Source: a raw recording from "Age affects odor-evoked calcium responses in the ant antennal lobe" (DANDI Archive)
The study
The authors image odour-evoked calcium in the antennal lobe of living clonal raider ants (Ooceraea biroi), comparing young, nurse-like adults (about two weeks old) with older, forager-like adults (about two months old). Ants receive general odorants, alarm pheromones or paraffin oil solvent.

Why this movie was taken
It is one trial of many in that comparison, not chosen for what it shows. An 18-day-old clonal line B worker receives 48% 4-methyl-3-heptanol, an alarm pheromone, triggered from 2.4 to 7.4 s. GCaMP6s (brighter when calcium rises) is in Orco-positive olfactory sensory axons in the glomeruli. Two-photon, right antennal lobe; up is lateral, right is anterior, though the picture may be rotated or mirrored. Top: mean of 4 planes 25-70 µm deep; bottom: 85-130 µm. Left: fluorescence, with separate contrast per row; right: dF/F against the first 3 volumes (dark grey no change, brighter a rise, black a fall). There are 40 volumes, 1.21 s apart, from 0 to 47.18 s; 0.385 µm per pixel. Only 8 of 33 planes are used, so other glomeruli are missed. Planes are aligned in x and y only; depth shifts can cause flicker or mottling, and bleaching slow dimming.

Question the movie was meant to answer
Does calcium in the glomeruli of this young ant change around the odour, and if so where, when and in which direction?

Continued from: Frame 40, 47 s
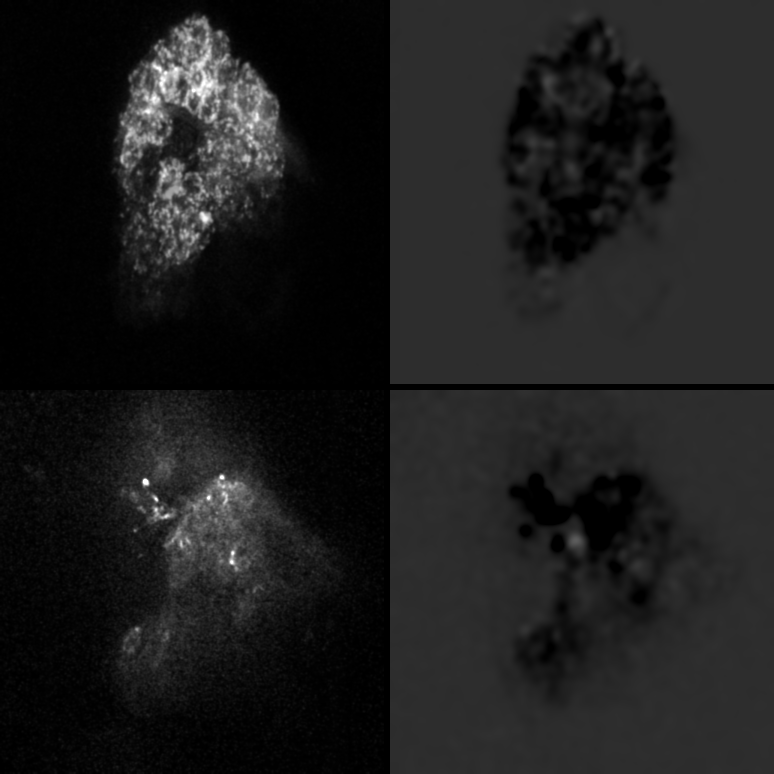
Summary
Odorant-receptor neurons in the antenna send Orco-positive axons into the antennal lobe. There they deliver calcium-dependent input to projection neurons and local interneurons, glomerulus by glomerulus. GCaMP6s here reports that input only.

At rest (0 s), terminals formed a dense shallow mosaic, with a bright axon bundle and fainter glomeruli deeper. During the pheromone pulse (2.4-7.4 s), no glomerulus filled with a clear rise. A small medial patch brightened at about 5-6 s, but it had been equally bright before the odour. Both shallow flanks fell by about 10% at 6 s.

Afterward, the shallow falls came and went, often within one volume, partly clearing at 27 s and returning at 29 s. Deeper, the path linking the bundle to the glomerular mass repeatedly lost and regained signal. A strand beside the bundle brightened from 8 s, peaked about 65% above baseline at 13 s, and faded to baseline by about 30 s. A separate spot about 8 µm away rose as it faded and was still raised at 47 s. Changing glomerular outlines make depth movement the likeliest cause of the fast swings. Beneath them the shallow lobe dimmed to about 17% below baseline and the deep planes to about 26% below, probably with a large share from bleaching.

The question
Partly. Fluorescence changes around the odour, but I cannot assign any change to odour-evoked calcium. No glomerulus in the sampled planes shows a rise filling it during or soon after the pulse (4-10 s). The medial patch at 5-6 s is ruled out as good evidence by its pre-odour brightening. The deep strand is strong, but it starts about 6 s after the trigger and peaks about 11 s after it, and no comparable rise appeared near the matching place in another trial of this ant with the same odour. In another young ant given this odour, one small deep site rose within about 1.2 s of the trigger, peaked near 60% at 4.8 s and decayed over about 20 s, so an early response of this size is visible with this imaging. Falls dominate, but they come with altered outlines, dimmed axon tracts and slow lobe-wide dimming, so inhibition is unproven. A small response, or one in unsampled glomeruli, could be missed. One young ant's trial cannot support a comparison with older ants.

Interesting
1. A gap within the shallow mosaic contains few labelled terminals throughout. It could hold projection-neuron or glial processes, a trachea, or Orco-negative glomeruli. The gap is clear; its identity is a guess. Co-staining for synapses, glia and projection neurons would test it.

2. Several glomeruli have bright rims and dimmer centres (0, 22 s). Sensory axons may occupy the outer layer, leaving the core to other neurites. I am moderately confident, since planes are averaged. High-resolution stacks with labelled projection neurons would show whether input is layered.

3. The strand beside the deep bundle, already visible as a bead at rest, brightens, fades and ends below baseline, while a neighbouring spot takes over. This exchange is probably displaced axons or a glomerulus moving through the planes, but slow calcium elevation in the strand is possible; confidence in activity is low. Solvent trials, a calcium-insensitive second fluorophore and registration in depth would separate these. Simultaneous recording of muscle and heart activity could identify what moves the lobe.

